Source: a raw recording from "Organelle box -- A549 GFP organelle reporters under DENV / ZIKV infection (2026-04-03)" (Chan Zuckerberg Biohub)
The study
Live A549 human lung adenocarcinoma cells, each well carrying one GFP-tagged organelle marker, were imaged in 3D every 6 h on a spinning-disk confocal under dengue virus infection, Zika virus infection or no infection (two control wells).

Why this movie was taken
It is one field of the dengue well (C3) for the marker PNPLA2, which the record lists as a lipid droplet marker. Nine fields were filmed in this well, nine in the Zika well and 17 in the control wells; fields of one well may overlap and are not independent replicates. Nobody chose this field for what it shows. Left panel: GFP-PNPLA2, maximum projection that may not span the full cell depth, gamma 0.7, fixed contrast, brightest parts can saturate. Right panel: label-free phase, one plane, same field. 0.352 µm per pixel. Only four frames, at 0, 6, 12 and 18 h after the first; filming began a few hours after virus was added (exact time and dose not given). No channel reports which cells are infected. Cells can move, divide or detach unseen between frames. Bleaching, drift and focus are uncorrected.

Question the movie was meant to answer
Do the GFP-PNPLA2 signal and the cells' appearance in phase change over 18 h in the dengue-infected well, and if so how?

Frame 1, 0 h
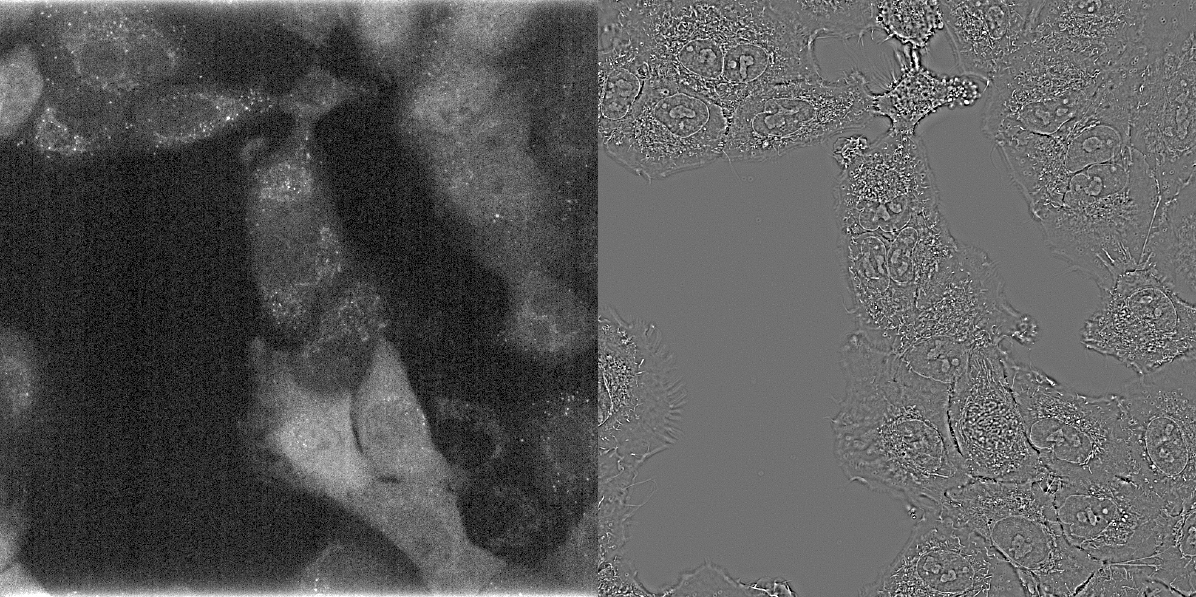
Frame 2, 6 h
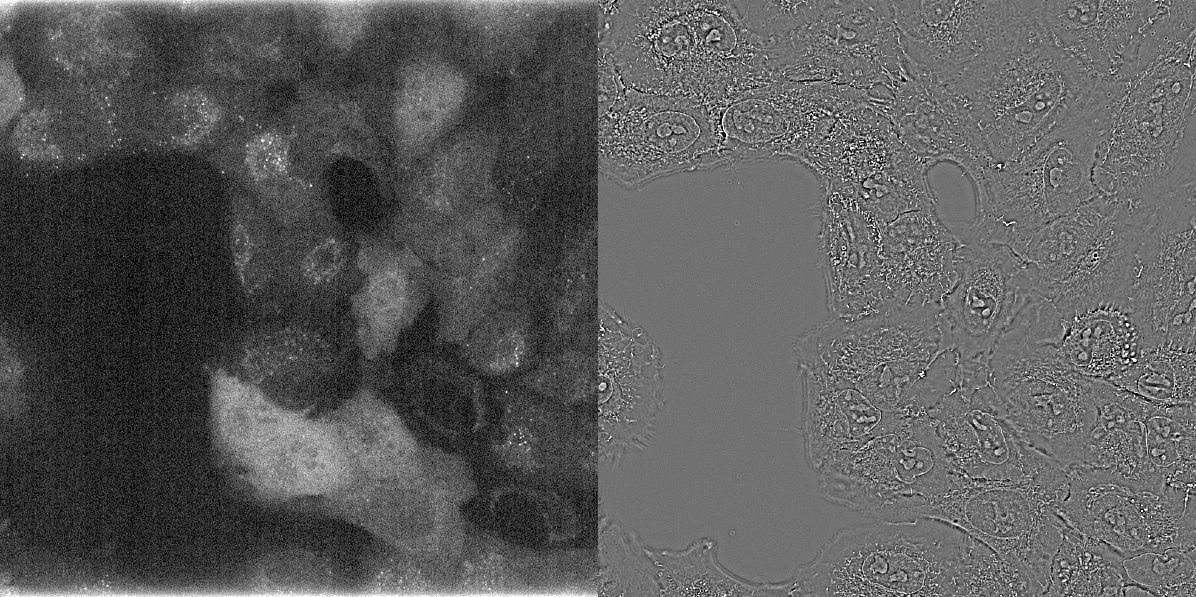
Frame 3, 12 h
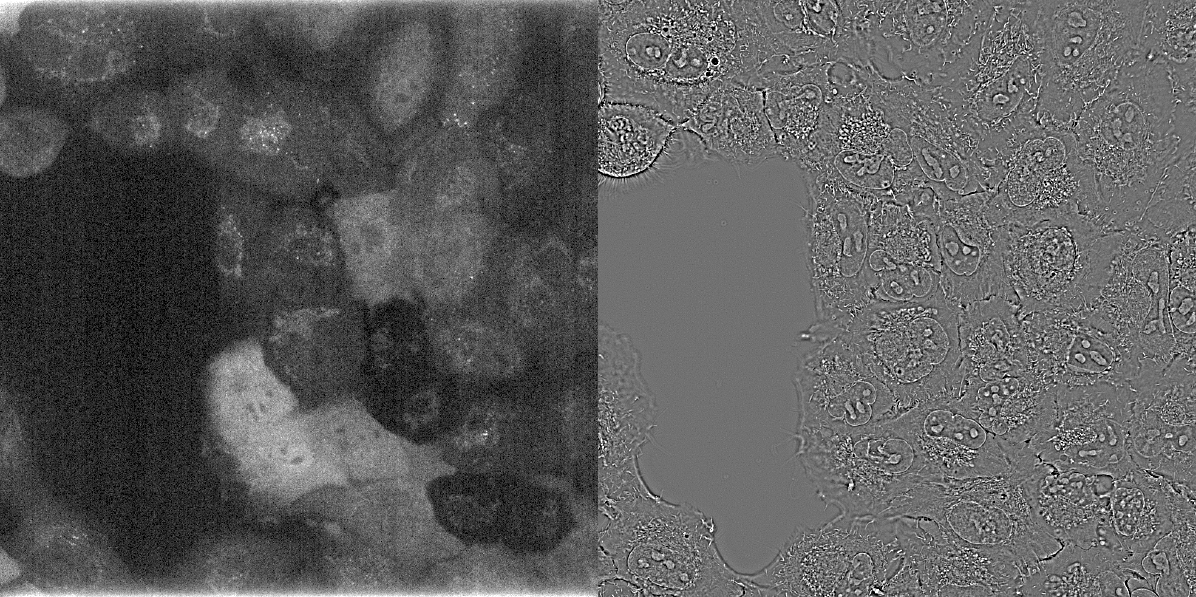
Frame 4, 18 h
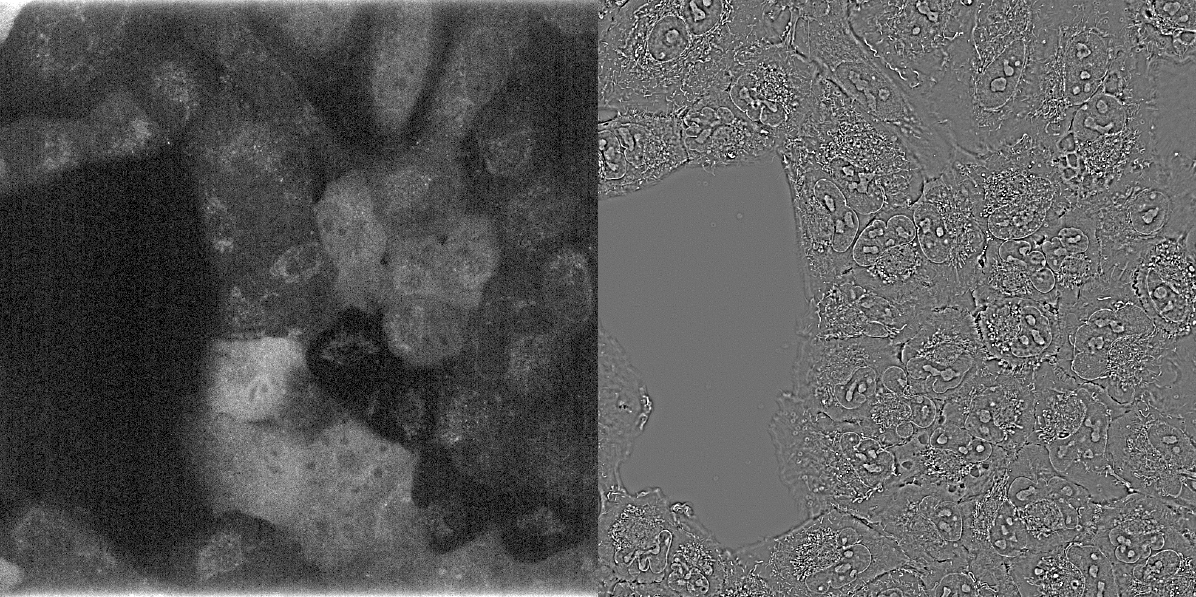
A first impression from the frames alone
Nuclei become kidney-shaped or lobed around a dense juxtanuclear organelle mass. Nuclei that were mostly smooth ovals at 0 h are notched by 12 h and often lobed at 18 h, by-eye about a third and then half. A granular mass often sits in the hollow. Dengue is known to gather ER membranes into perinuclear replication compartments, and such a mass could indent the nucleus. Crowding, or ordinary gathering of organelles at the centrosome, could do the same. Three control fields showed fewer such nuclei, but two other dengue fields overlapped the control range, so a viral cause is only a guess.

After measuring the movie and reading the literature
Nuclei turn kidney-shaped around clustered organelles
In one dengue-well field, notched or lobed cell nuclei rose from 1 of 21 to 20 of 35 in 18 hours, but 20 of 86 nuclei in three uninfected fields looked the same by then, so the virus cannot be named as the cause.

No test of cause could be run: nothing in these movies marks infection, centrosome, vimentin or viral replication. What follows separates what is seen from what is guessed.

Seen: at 0 h most nuclei here are smooth ovals; by 18 h many are kidney-shaped or lobed. In shuffled tiles, concave or lobed nuclei rose from 1 of 21 to 20 of 35. In all 15 clearly outlined examples picked, the hollow lies on a granular mass; they were picked, not sampled. A texture test agreed in only 10 of 15 (p = 0.08), with several comparison points on cell borders. GFP-PNPLA2 was not measurably higher in the hollow (7 of 15, p = 0.80), so no claim about lipid droplets is kept. The scorer had seen the frames beforehand, and 12 h was not counted.

Not special to dengue: three uninfected fields went from 3 of 50 to 20 of 86, and one of them reached 12 of 33, with masses in all 10 hollows picked. The second dengue field reached 11 of 34 and the Zika field 8 of 32, both within the control range. Only this field, chosen because a reader noticed the feature, exceeds controls (p = 0.0006 by nucleus). Taking fields as the unit, infected against control gives p = 0.4. All dengue fields share one well.

This is the densest field, but density did not predict concavity tile by tile, and the excess survived adjustment; the density range is narrow, so crowding is not excluded. The GFP projection plays no part in the nuclear count. The phase is one plane, so a change in where nuclei are cut could alter apparent shape; rims are sharp at both times, and 3D was not tested.

Nearest known result: Zika makes a viroplasm beside a bean-shaped nucleus (PMC8699624). Zika, and similarly dengue, gather ER in perinuclear main compartments (PMC10754076); Zika and West Nile vesicles cluster at the MTOC in A549 cells (PMC13288479). Without virus, vimentin is needed for TGF-beta to misshape A549 nuclei (PMC11647624). Both routes are known. All that could be new is a dengue counterpart seen live, which is not established. The record says nothing on it, and no source paper was found.

My judgement: a non-viral, time-dependent process, crowding included, is the main contributor (about 60%); dengue about 25%. To settle it, score all fields with the archive's nuclear stain, then compare antigen-positive with neighbouring antigen-negative cells. Equal concavity would exclude the virus.

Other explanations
1. Dengue replication compartment or virus-induced aggresome. For: main excess; Zika gives bean-like nuclei beside its viroplasm (PMC8699624); dengue also replicates in perinuclear main compartments (PMC10754076). Against: DENV_7 11/34 and ZIKV_5 8/32 are within control range; field-level p = 0.4; same masses in controls; no marker. About 25%.
2. Crowding (part of the 60% above). For: main is the densest field; density raises nuclear wrinkling in MCF10A (PMC13650492). Against: no tile-level correlation; lobed nuclei also line the free gap. About 20 of the 60 points.
3. Field or clone differences, such as nuclei left multi-lobed by faulty mitosis. For: one selected field; some nuclei look like several small lobes. Against: rise across many cells. About 10%.
4. One-plane or focus effect: a lobed 3D nucleus can look oval if cut elsewhere, and flattening or rounding of cells over time could change the cut. For: single phase plane, 3D not tested. Against: rims sharp at both times and the same processing in all movies. About 5%.

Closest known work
PMC8699624 (passages opened), nearest: Zika forms a mostly toroidal viroplasm and the nucleus is typically a concave bean shape beside it. Same: concave nucleus around a juxtanuclear mass. Differs: Zika with viral markers; here dengue well, no marker, controls share the shape. Left as new: only a possible dengue counterpart seen live and label-free, not established.
PMC10754076 (passages opened): Zika, similarly dengue, ER compartments in a perinuclear main compartment; Zika rise from 16 hpi. No nuclear-shape statement in passages read.
PMC13288479 (passages opened): WNV and Zika vesicles cluster on one side of the nucleus at the MTOC in A549 with a vimentin cage. No nuclear-shape or DENV passage found.
PMC11647624 (passages opened): vimentin at the concave side of misshapen MDA-MB-231 nuclei; TGF-beta dysmorphia in A549 needs vimentin. No virus.
PMC13650492 (passages opened): nuclear wrinkles rise with density; MCF10A, wrinkles not kidney shapes.
PMC9640912 (opened), PMC13517270, PMC10766649: no nuclear-shape passage found.

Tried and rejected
Automatic texture-clustering measure: its CV fell with time in most movies and it did not separate the visible cases; not validated, so not counted either way. Hollow versus convex-side test: 10/15 in main for phase, 7/15 for GFP; went against the claim of PNPLA2 enrichment, and overlay showed poor comparison points. Density correlation: null. Field-level test: p = 0.4. Automatic nuclear outlines not attempted; tracking the same nucleus over 6 h not reliable.

